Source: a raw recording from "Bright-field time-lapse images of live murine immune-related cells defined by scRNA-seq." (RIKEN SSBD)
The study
The depositors filmed single live mouse cells, then isolated each with an automated cell picker and profiled it by single-cell RNA sequencing, which gave its type. One set covers three cell lines (T cell, leukemia, hematopoietic progenitor); the other covers primary peripheral blood mononuclear cells (CD4+ T, CD8+ T and B cells).

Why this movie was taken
It is one of many recordings in a collection pairing label-free movies with sequencing-defined cell types, and was not chosen for any event. It shows one primary CD4+ T cell; no treatment, stimulus or control is recorded, and medium, temperature and substrate are unknown. Greyscale transmitted light, Nikon Ti2-E inverted microscope, 20x objective, one focal plane; brightness is optical contrast and depends on focus, not a reporter. Single panel, 30 frames, 1 min apart, 0 to 29 min. The field is a 32 x 32 µm crop, enlarged 4x (bicubic) from 100 x 100 px to 0.08 µm per pixel, so the enlargement adds no real detail. Contrast is fixed; no frames were dropped or averaged. The crop appears re-centred on the cell in each frame (inferred), so travel across the dish cannot be read. Any other cell in view is of unknown type.

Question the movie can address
What do the outline, size, internal texture and optical contrast of this cell look like over 29 minutes, and do they change?

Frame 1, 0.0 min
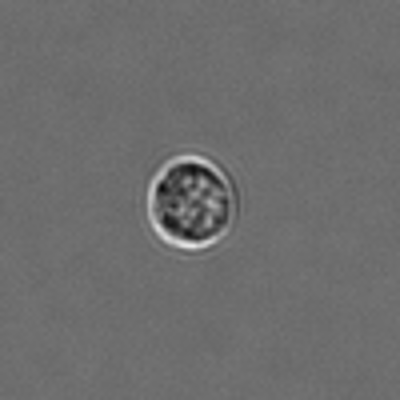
This is a single mouse CD4+ T cell from blood, identified by its transcriptome after filming. In such a lymphocyte, a nucleus rich in condensed chromatin normally fills most of the volume, leaving a thin shell of cytoplasm with a few mitochondria and vesicles. Beneath the membrane, cortical actin and myosin, tethered by ERM proteins, hold the cell round. When chemokine, adhesion or antigen-receptor signals loosen that cortex, T cells elsewhere polarise within minutes, extending an actin-rich front and a trailing uropod. No stimulus is recorded here, so the movie probes what the cell does unprompted over half an hour.

The cell now looks unpolarised and intact: its outline is smooth and nearly round, slightly taller than wide and a little flattened along one flank, with no lamellipodium, uropod or bleb. It measures roughly 6–7 µm across inside its bright refractive rim, consistent with a small resting lymphocyte rather than an enlarged blast. The mottled interior probably combines clumped chromatin with overlying organelles, but unlabelled contrast in one focal plane cannot separate them. The sharp, continuous edge suggests an intact membrane, though it does not prove viability. No neighbour touches the cell, so contact with another cell is not shaping it at this moment.

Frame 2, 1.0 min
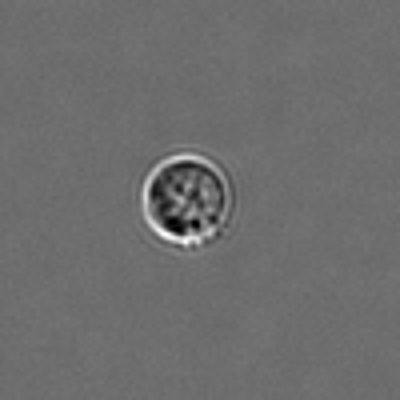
The cell has probably begun remodelling its cortex at one place while the rest stays taut. The overall outline has become rounder, losing the flattened flank, but about a fifth of the margin is now uneven: its smooth rim is broken into tiny knobs and notches less than a micrometre across. Small ruffles, short protrusions or incipient blebs could all look like this, formed where actin assembles locally or where the membrane loosens from its cortex. Material stuck to the surface, or a rough patch rolled into view, is also possible.

Just inside that stretch and beside it, dense dark spots now stand out against the membrane, perhaps vesicles or mitochondria gathered there. The mottling elsewhere has also rearranged, so the cell may simply have rotated or shifted in focus within the minute. Cell size is essentially unchanged, giving no sign of swelling or shrinkage. One patch is not yet front-and-rear polarity; its persistence will tell.

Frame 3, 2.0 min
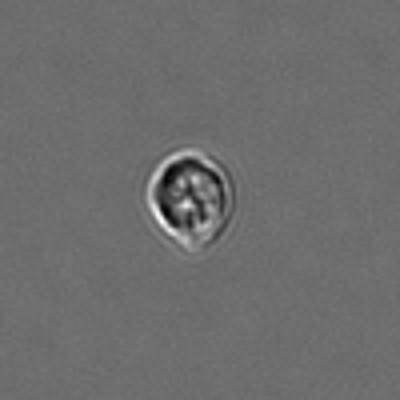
The T cell has broken its round symmetry, drawing out into a teardrop within a minute. Its tapered tip lies on the same side as the uneven margin seen at 1 min, which favours local cortical remodelling there over stuck debris. The cell is now about 8 µm long and slightly narrower, so it has probably redistributed its volume rather than grown. Actin pushing outward at the tip, or myosin squeezing the flanks where the cortex is weaker, could both do this.

The tip is pale and the dark spots beside it are gone, while the textured interior, probably mostly nucleus, stays in the broader body. A stiff nucleus excluded from a cytoplasm-filled projection would look like this. The opposite margin has also become slightly angular, so the cortex may be changing shape more widely.

The cell has shifted about 2 µm against the still background texture, obliquely toward the tip's side, so the tip is more likely to be leading than trailing. So small a step need not be crawling, and passive drift would carry any projection along. Rotation could also have brought an existing projection into profile.

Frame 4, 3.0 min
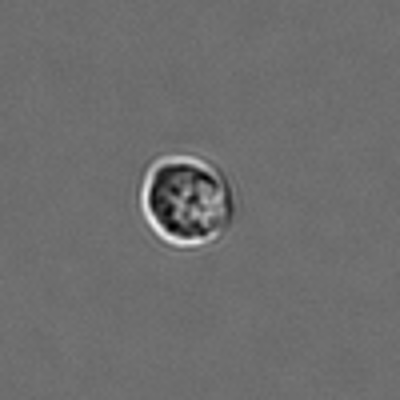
The T cell has pulled in its tapered tip and is nearly round again, about 7.3 µm in both directions. The teardrop was therefore a brief excursion, not the start of stable front-and-rear polarity. The cell moved less than 0.5 µm against the background, so the tip came in without the body advancing over it. Cortical tension, probably from actomyosin, could draw such a projection back within a minute once local actin growth stops.

The cell may still be asymmetric. Its pale, dark-spot-poor zone now lies under the neighbouring flank, about a quarter-turn from the former tip, behind a thin dark edge. A thin, broad bulge of cytoplasm would look like this, with the soft or organelle-poor region spreading or shifting sideways as the tip withdrew. The thin edge alone is weak evidence, because a round T cell in the same collection also has its thinnest rim on this side, probably from slightly off-axis light. Dark spots, perhaps mitochondria or vesicles, cluster on the other side of the cell.

Rotation remains a serious alternative: a turn could carry the pale zone round and point the tip toward or away from the viewer, hiding it without retraction.

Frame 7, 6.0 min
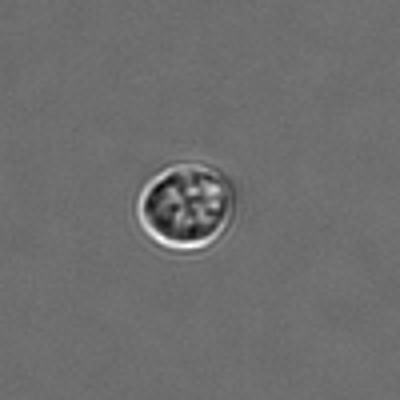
The T cell has begun to travel while ending a second brief asymmetry. Against the still background it moved about 15 µm in three minutes, at 4–6 µm/min, toward its pale flank. At 4 min that flank was still pale inside and bulged slightly, so the region outlasted the teardrop. By 5 min it had narrowed to a small ragged corner, with the adjoining margins pulled nearly straight, and by 6 min a smooth edge encloses the cell again. In blebbing cells elsewhere, actomyosin cortex re-forms beneath the detached membrane and its contraction can draw the bleb in (PMC9337749), which would fit this order. A small pseudopod withdrawing would too.

A soft flank on the leading side fits weak crawling. Flow, tilt or rolling could carry a weakly attached cell just as well: a nearly round CD8+ T cell in the same collection travels in the same general direction at over 9 µm/min.

The cell is now slightly oval, about 7.4 by 7 µm, with no lasting projection and no clear change in size. Its interior went from soft-textured to coarsely mottled in the last minute, too abruptly to assume that chromatin or organelles reorganised; rotation or a focus shift could explain that, and could also have turned the soft patch out of profile.

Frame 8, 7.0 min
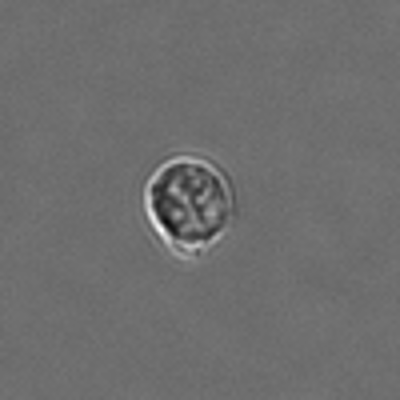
The T cell has probably let its membrane bulge at one pole, beginning a third brief asymmetry after little more than a minute of smooth outline. A shallow cap, roughly 2–2.5 µm wide and just under 1 µm high, now sits where the rim was thick and unbroken at 6 min. Beneath its thin outer edge, a second bright contour continues the line of the round body. Membrane lifting off an older cortex would leave such a double edge, which favours a bleb, but a small actin-driven ruffle or cytoplasm capping the nucleus could look similar. The tiny dark spot at the cap's side may be a vesicle or attached material.

The body has also changed from wider than tall to slightly taller than wide, and its coarse mottling has softened into a branching pattern. Rotation could explain both, so whether this is a new site or the former soft flank turned into profile remains open. The main body shows no clear size change.

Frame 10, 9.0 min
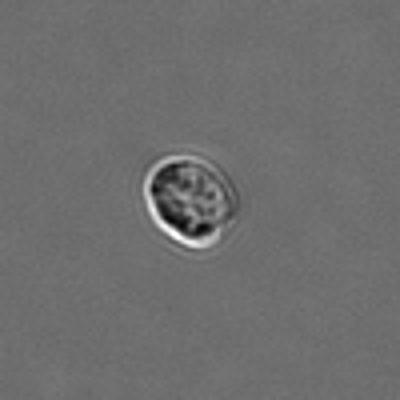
The T cell has not simply rounded up after the cap of 7 min; it has again become two-sided. By 8 min the cap had gone from its pole, and the nearest part of the adjoining flank was ragged, with a pale, granular zone beneath a thin edge. By 9 min the fragments have given way to a smoother edge ending at a small notch. Dark material, perhaps chromatin or organelles, now lies mostly against the opposite margin, though the thick bright rim there says little about the cortex, because it lies on much the same side in every frame.

The deformed site has moved roughly 60° round the margin in two minutes, as travelling blebs do in some other cells when one edge re-forms cortex while the next detaches. The whole cell turning, with one persistent soft side, fits as well, and the rearranged mottling suits it. This recurrence makes my "third asymmetry" at 7 min possibly another view of that side.

Meanwhile the cell moved another 7 µm, and its ragged, notched flank now faces the direction of travel. The soft side may therefore be a weak leading edge, although drift is not excluded. The cell is now oval, roughly 8 by 6.5 µm, without clear growth.

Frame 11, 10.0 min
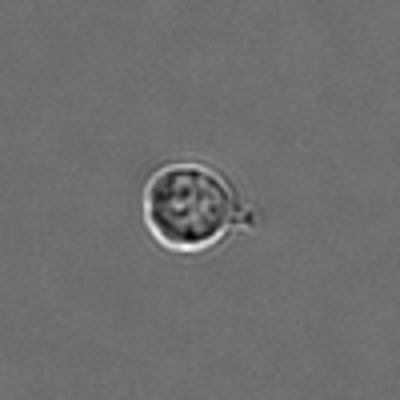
The T cell has rounded its body and now carries a narrow stalk, about 2 µm long and 1 µm wide, ending in a small dark knob. The stalk arises next to the notch seen at 9 min and points almost exactly along the cell's path, which carried it about 4 µm farther in this minute. The flank around it has otherwise gained a nearly continuous edge, so the cell has probably re-tensioned most of its cortex and confined the soft region to this one outlet.

Its angular, stalked form fits a simple round bleb poorly, and its forward position argues against a uropod-like tail or a tether anchored to the dish, either of which should trail. Actin pushing out a slender pseudopod fits better. A stuck vesicle or fragment, or a projection turned into profile, remains possible, and drift could still supply the travel.

The body is about 7.4 by 7 µm, so volume was probably redistributed rather than gained. Dark material is less concentrated along one side, which keeps rotation or a focus shift in play.

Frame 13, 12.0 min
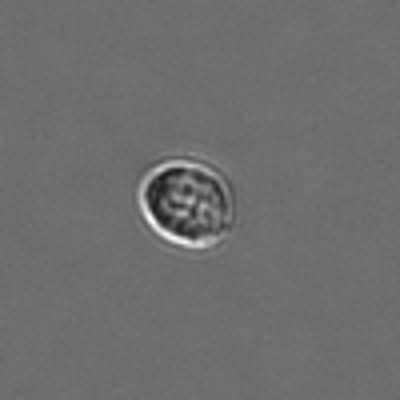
The T cell has probably drawn its stalk back within a minute and then re-tensioned most of the soft side. By 11 min the stalk has gone, leaving a low, ragged fringe with small dark spots outside a pale zone. By 12 min a thin, nearly continuous edge covers that flank, interrupted by one small notch. Actomyosin pulling in a projection as cortex re-forms beneath it would fit this order. The stalk could also have tilted out of profile, or a stuck fragment moved; no free fragment is visible.

The cell advanced about 10 µm over these two minutes, so it kept its pace after losing the stalk, and a single projection is not what moves it. The irregularity has stayed on roughly the same side since 9 min, the side facing forward. That favours one persistent soft side over bulges at random sites, and large in-plane turns are less likely here. The cell is again a slanted oval, roughly 8 by 6.5 µm, without clear growth. Its interior changed in both minutes, so tilt or focus still matters.

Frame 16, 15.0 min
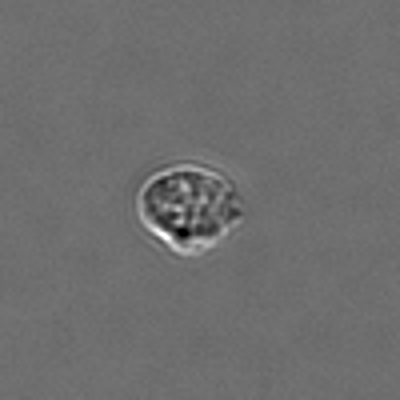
The T cell is now deforming at two places, so its cortical remodelling is no longer confined to one outlet. At 13 min the notch gave rise to a small knob, about 2 µm wide, with the body's bright edge running across its base, as if membrane had bulged beyond an older cortex. By 14 min the knob was gone and the flank beside it was pale and granular behind a weak edge, so the soft side persisted while its projection lasted about a minute.

By 15 min that flank has drawn into a short point, and the neighbouring margin, smooth until now, bulges in a cap roughly 4 µm wide. Myosin-driven pressure may be lifting membrane there, or actin may be pushing a broad pseudopod; a tilt could also bring a hidden bulge into profile. The cell moved about 20 µm in these three minutes, up to 9 µm in one, and the point and the cap lie on either side of its heading. The soft region may thus have widened across the front instead of moving to an unrelated site.

A dense spot about 1 µm across, perhaps a vesicle or organelle cluster, lies at the cap's base, although focus affects its darkness. The cell spans about 8.5 by 7.5 µm, with the increase mostly in its projections, so swelling is not established.

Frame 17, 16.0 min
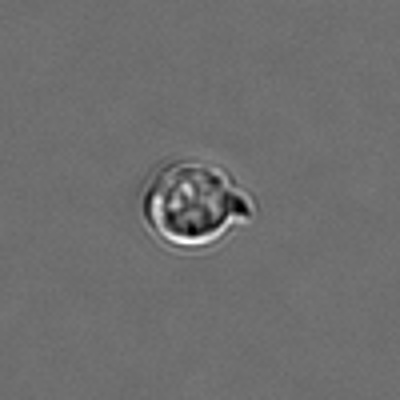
The T cell has probably withdrawn its broad cap and concentrated its deformation in one outlet on the recurrent soft side, during its fastest minute so far: it moved about 11 µm. The short point there has become a hooked projection, roughly 2 µm long and 2.5 µm wide at its base, while the former cap margin is again smooth. The dense spot remains just inside that margin, so a large turn is a less likely explanation for losing the cap. Tension regained there could push cytoplasm toward the softer outlet, although actin growth inside the projection could also extend it.

The projection faces within about 25° of the direction of travel, which suits a pseudopod and makes a trailing tail unlikely. The body's dark edge continues across its base, as an older cortex or the edge of the nucleus might, so a bleb remains possible. Because the dense spot kept its place, the cell probably did not simply roll that far, but sliding with a flow would look the same as crawling.

A thin outer contour on the opposite flank may be a shallow membrane lift or a change of height or focus. The body is now nearly round, about 7 µm across, so shape changed without evident growth. The outlet's return, after 10 and 13 min, again favours a lasting soft side.

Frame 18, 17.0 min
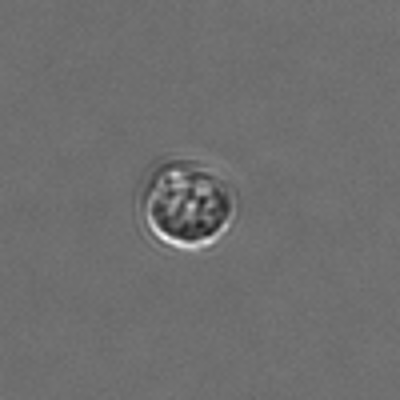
The T cell has probably withdrawn its hooked projection within a minute and restored a continuous cortex across its base, slowing from about 11 to 3 µm/min as it did so. The former outlet is now a smooth curve without a stump or notch, and no free fragment lies nearby, which argues against shedding. Actomyosin drawing membrane and cytoplasm back as local actin growth stopped would suit this speed. The slowing fits a projection that had helped to move the cell, but one such pairing could be chance.

The body remains nearly round, about 7 µm across; a projection that small held only a few percent of the cell's volume, so its return would not measurably enlarge the body. Rounding is not quite uniform: a flank about a third of a turn from the former outlet, near the thin outer contour of 16 min, is pale and weakly rimmed, perhaps a shallow membrane lift or thin cytoplasm. That makes one fixed soft side less certain. The dense marginal spot is no longer distinct and the interior has become finely mottled, so tilt or a focus shift may also have hidden the projection.

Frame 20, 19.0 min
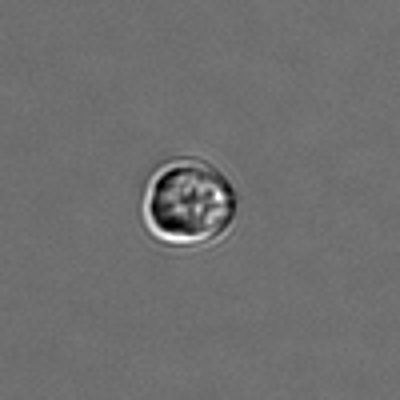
The T cell has closed a pale flank that had come to face backward and is now tapering at the front, so its deformed site is not fixed in one place. It sped up again, moving about 16 µm in these two minutes. By 18 min the flank that was pale at 17 min had gained a bright rim, except for one dark-spotted notch less than a micrometre wide, almost directly behind the cell. The cell was then a slanted oval, about 8 by 6.5 µm, with a blunt shoulder toward the front. A smooth front with an irregular rear would suit a crawling cell retracting its tail, or a drifting cell with an unrelated surface notch.

By 19 min the notch has sealed, and the forward side, near the 16 min outlet, tapers slightly with pale, granular material beneath. Cortex re-forming at the rear could raise pressure and push cytoplasm forward; a half-turn of one soft side would look similar.

Dark material now lines the rear side, perhaps chromatin or organelles displaced from the pale zone. Contrast has sharpened across the whole cell, however, so a change in height or focus probably contributes. At about 7.4 by 7 µm, the cell shows no growth, and neither side has become a lasting front.

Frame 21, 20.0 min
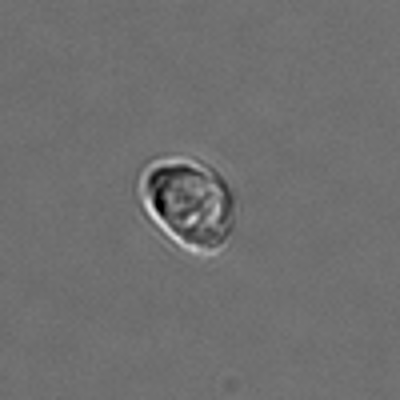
The T cell has probably squeezed itself along one axis, changing the shape of the whole body rather than pushing out a small local knob. From nearly round at 19 min, it is now a slanted oval of about 9 by 6 µm, the most elongated body in these notes. It lengthened as it narrowed, and its projected area stayed similar, so this looks like redistribution without swelling.

A finely granular lobe, about 3 µm wide, fills the end next to the flank that was tapering at 19 min. A small break in the flank's dark edge marks its base. Dark material stays toward the opposite end, perhaps nucleus or crowded organelles, as if softer cytoplasm had moved into the lobe. Myosin tightening the flanks, one now nearly straight, could drive that flow; actin growth in the lobe could pull the cell out similarly.

The long axis lies within about 25° of the cell's path, with the lobe in front, and the cell moved some 4 µm in this minute. That is the layout of a polarising T cell, but the cell travels no faster than before, and earlier asymmetries faded within minutes. Tilt of an already elongated cell could also contribute.

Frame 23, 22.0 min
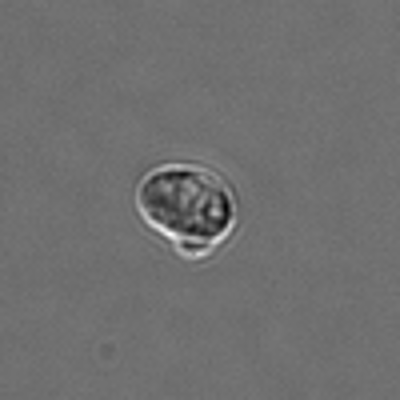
The T cell has probably lost its elongation within a minute, then re-tensioned most of its soft side and confined the deformation to one small outlet. By 21 min it was nearly round, about 7–7.5 µm across. The granular lobe had shrunk to a pale, weakly rimmed zone, so the 20 min stretch did not become stable polarity.

By 22 min a rounded cap, about 3 µm wide and just over 1 µm high, stands close to where that weak margin met the thick rim. The body's bright edge runs unbroken across its base, and a second bright edge encloses it, as at 7 and 13 min. Membrane lifted off an older cortex by myosin-driven pressure would look like this, favouring a bleb, though a short pseudopod remains possible.

The formerly thin-edged flank is now brightly rimmed, consistent with rebuilt cortex. The body is again oval, roughly 8 by 6 µm, without clear growth. Its mottling has rearranged throughout, so tilt or focus may also contribute.

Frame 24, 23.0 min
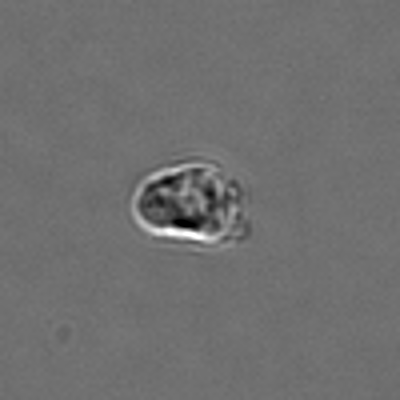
The T cell has probably withdrawn its rounded cap within a minute and shifted its deformation to the adjoining end, which now carries a ragged fringe about 4–5 µm wide and 1.5–2 µm deep. Several small knobs and folds make up this fringe, so actin-driven ruffling or a cluster of small blebs fits better than one smooth bleb. The body's bright edge still runs behind it, interrupted in places, as an older cortex or the edge of the nucleus might.

The former cap side is again smooth, and the body tapers away from the fringe, giving the cell a blunt, two-ended shape roughly 9 by 6 µm without clear growth. The cell advanced almost 4 µm, fringe first, relative to both the background texture and a faint out-of-focus particle; the two keep step exactly, so the particle is not floating. A ruffling front on a tapering body is what a crawling T cell would show, although the cell also travelled while round, so drift may supply part of the motion. Rearranged mottling and a new dense patch beneath one flank leave rotation possible.

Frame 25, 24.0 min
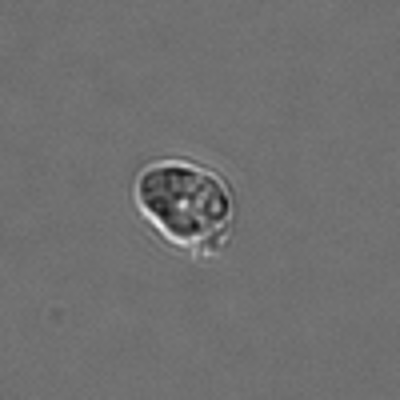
The T cell has probably kept its ragged fringe for a second minute while swinging it round by about 45°, instead of withdrawing it like most earlier projections. The cell's long axis has swung the same way by about 30°, so the whole cell turning fits better than a new outlet opening. The fringe is now about 3 µm wide and 1.5 µm deep, reduced to a few small knobs and spikes behind which the body's edge is largely continuous. Local actin growth may be fading as cortex re-forms there.

The cell has slowed to about 1.5 µm/min, still roughly fringe first, as the still particle and background show. A shrinking fringe and a slowing cell would go together if the fringe were a working front, but a step this small could also come from the turn itself.

The body has shortened to a blunter oval, about 8 by 6.5 µm, without clear growth. A bright central spot and the rearranged mottling may reflect focus.

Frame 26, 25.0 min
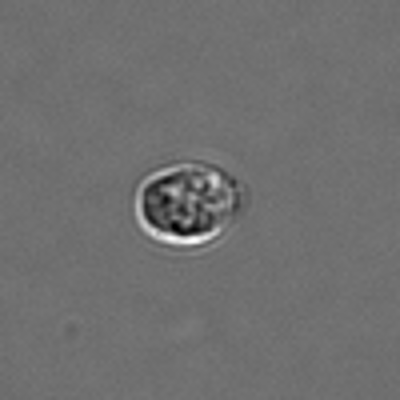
The T cell has probably drawn in its ragged fringe within a minute, while keeping one soft side. The knobs and spikes are gone, leaving a pale, granular end behind a weak edge, with a few dark spots under 1 µm along its outside. These may be folded remnants of the fringe, tiny new protrusions or vesicles. This end lies about 45–60° round from the fringe, and the cell's long axis has swung back by a similar angle, so a whole-cell turn again fits better than a new weak site. Dark material lies away from the pale end, perhaps nucleus or organelles crowded out of the soft cytoplasm.

Against the still particle and background, the cell stepped back about 1.6 µm, away from the side where the fringe had been. The fringe therefore led while it stood out and the cell retreated as it came in, a pairing expected if the fringe held the dish. The step is small, however, and a turning cell could shift its centre this much. The cell stays about 8 by 6.5 µm, without clear growth.

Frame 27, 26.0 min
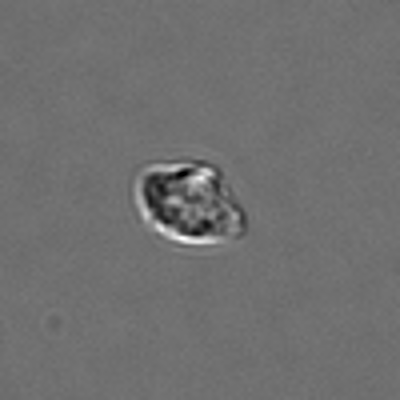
The T cell has probably reshaped its soft side again. The pale, weak-edged end of 25 min has split into a bright shoulder and a granular lobe about 2.5 µm wide. Between them runs a straight to slightly hollowed margin with faint knobs. Cortex holding firm there while softer patches on either side yield could do this, through pressure-driven bulging or local actin growth. The long axis has also swung by about 40°, so a turn of the whole cell or uneven tilt could contribute.

The neighbouring flank has flattened, making the body angular and roughly 9 by 6 µm along a slant, without clear growth. The interior pattern does not recognisably persist from the last minute, apart from dark material along one side and a new dense patch beside the shoulder.

The cell stepped forward again by about 1.5 µm, lobe side first, against the still particle and background. Since 23 min it has barely moved on, although its outline is among the most irregular of the movie so far, so vigorous deformation is not enough to carry it.

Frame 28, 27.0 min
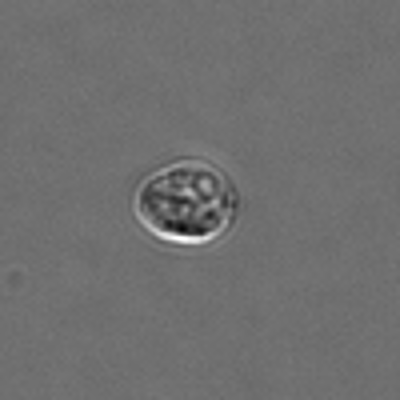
The T cell has probably re-tensioned most of its soft side within a minute, drawing in both the shoulder and the granular lobe. The hollowed margin between them has filled out, leaving a smooth, blunt egg of about 8 by 7 µm without clear growth. Actomyosin rounding the cell as local actin growth or membrane bulging stopped would fit. The soft side has not fully closed: a thin outer contour, well under 1 µm high, still stands off the body's bright edge there, with two small dark spots beside it. It may be a shallow membrane lift or a remnant of the lobe.

The cell's interior has become a coarse network with a pale oval about 1 µm across, possibly a vacuole or chromatin-poor area, although tilt or focus could reveal it.

The cell moved off again, about 4.5 µm in this minute against the still particle and background. It went obliquely, with the soft side at about 45° to its path, and it sped up as it became smoother. That fits renewed drift or sliding at least as well as crawling on a projection.

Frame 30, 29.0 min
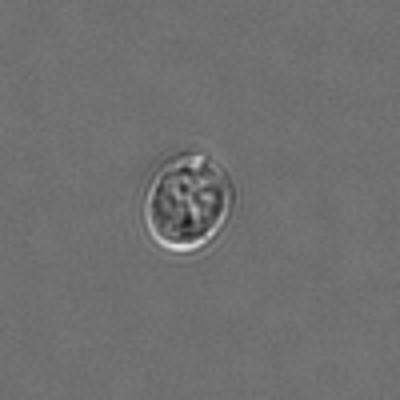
The T cell is travelling fast with a nearly smooth outline, about 8 and then 10 µm in these two minutes, along its earlier heading. By 28 min the outer contour and spots were gone, leaving a closed, slanted oval with dark material crowded toward the soft side. By 29 min the rim ends in a bright wedge beside a notch under 1 µm wide, next to a pale, thin-edged flank, as at 9 min. Local actin growth folding the membrane, or cortex yielding beside a firmer patch, could form it. The notch lies on the cell's flank, not its front.

The long axis swung by roughly 30° and then 50°, and the soft side followed, so the cell probably turned as it went; reshaping or tilt could mimic this. A smooth oval, turning and lying across its path, looks more like a cell sliding or rolling in a gentle flow than one crawling behind a front.

At about 8 by 6.5 µm, the cell ends without clear growth or fragmentation. Over 29 min it has moved about 130 µm almost straight, with projections mostly on its forward half. Its repeated projections and recoveries suggest an active cortex, without lasting polarity; whether they drove the travel, and what triggered them, remains unknown.

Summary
In a resting CD4+ T cell, a tense actomyosin cortex normally holds the membrane round a large nucleus, and local weakening of that cortex or actin growth deforms the cell. This cell began smooth and nearly round, became uneven at 1 min and drew into a teardrop at 2 min, then rounded by 3 min. From then on it travelled, mostly at 3–11 µm/min, while alternating between projection and recovery: a double-edged cap (7 min), a thin stalk (10 min), a knob (13 min), a broad cap with a point (15 min) and a hooked projection (16 min), gone at 17 min. The whole body stretched to about 9 by 6 µm at 20 min and was nearly round at 21 min. Another cap (22 min) gave way to a ragged fringe that lasted through 24 min, when the cell nearly stopped, and smaller bulges faded by 28 min as it sped up again. A notch remained at 29 min. Cortical yielding, local actin growth and actomyosin recoil probably drove the shape cycles, but no molecule was imaged, and tilt or rotation could mimic some changes. No front-and-rear polarity lasted.

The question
The movie answers this partly. Outline clearly changes: smooth at 0 min, capped at 7, hooked at 16, fringed at 23, and oval with a notch at 29. The body is usually 7–8.5 µm long, reaching about 9 µm when stretched. Its projected size at 0 and 29 min is similar, so no net growth is evident, although one plane cannot give volume. The interior stays mottled, but in most minutes its pattern cannot be matched to the one before, least of all at 22, 26 and 28 min. Whether organelles or chromatin moved, or the cell tilted or changed focus, cannot be decided. The rim is brightest on much the same side throughout, as around other T cells in the collection, so that part of the contrast is probably optical. Travel can be read after all, from the still background texture: about 130 µm net along a 142 µm path. The cause of the deformation, and of the travel, remains unanswered.

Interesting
1. Projections mostly stood on the forward half of the moving cell (4–16 and 19–27 min), so the soft side may be a weak, unstable front. Four other T cells in the collection also travelled in the same general direction, one of them nearly round, whereas a B cell stayed in place, so flow or tilt could carry this cell. Naive human T cells elsewhere crawl at about 14 µm/min when adherent and move at about 6 µm/min when not (PMC10562802), so speed alone does not decide. Confidence that it moved is high; that it crawled, low. Inert beads beside the cells, contact imaging and F-actin labelling would test it.

2. Caps at 7 and 22 min had a second bright edge across the base, whereas the 23 min fringe was many small knobs. The cell may switch between blebs and actin-driven ruffles. Confidence is moderate that the forms differ, low on mechanism. In cytotoxic T cells, lowering Arp3 replaces lamellipodia with blebs (PMC7028084), so membrane and actin labels at second intervals, with myosin or Arp2/3 inhibition, would separate them.

3. Most projections went within one to two minutes without visible fragments, suggesting reversible remodelling instead of progressive breakdown. Confidence is moderate; viability is unproven. Serum can polarise some naive human T cells only transiently (PMC10562802), so the medium itself might be the trigger. Annexin V and a viability dye, with the same cells compared on adhesive and inert surfaces and with or without serum or chemokine, would test stress, adhesion and stimulation as causes.

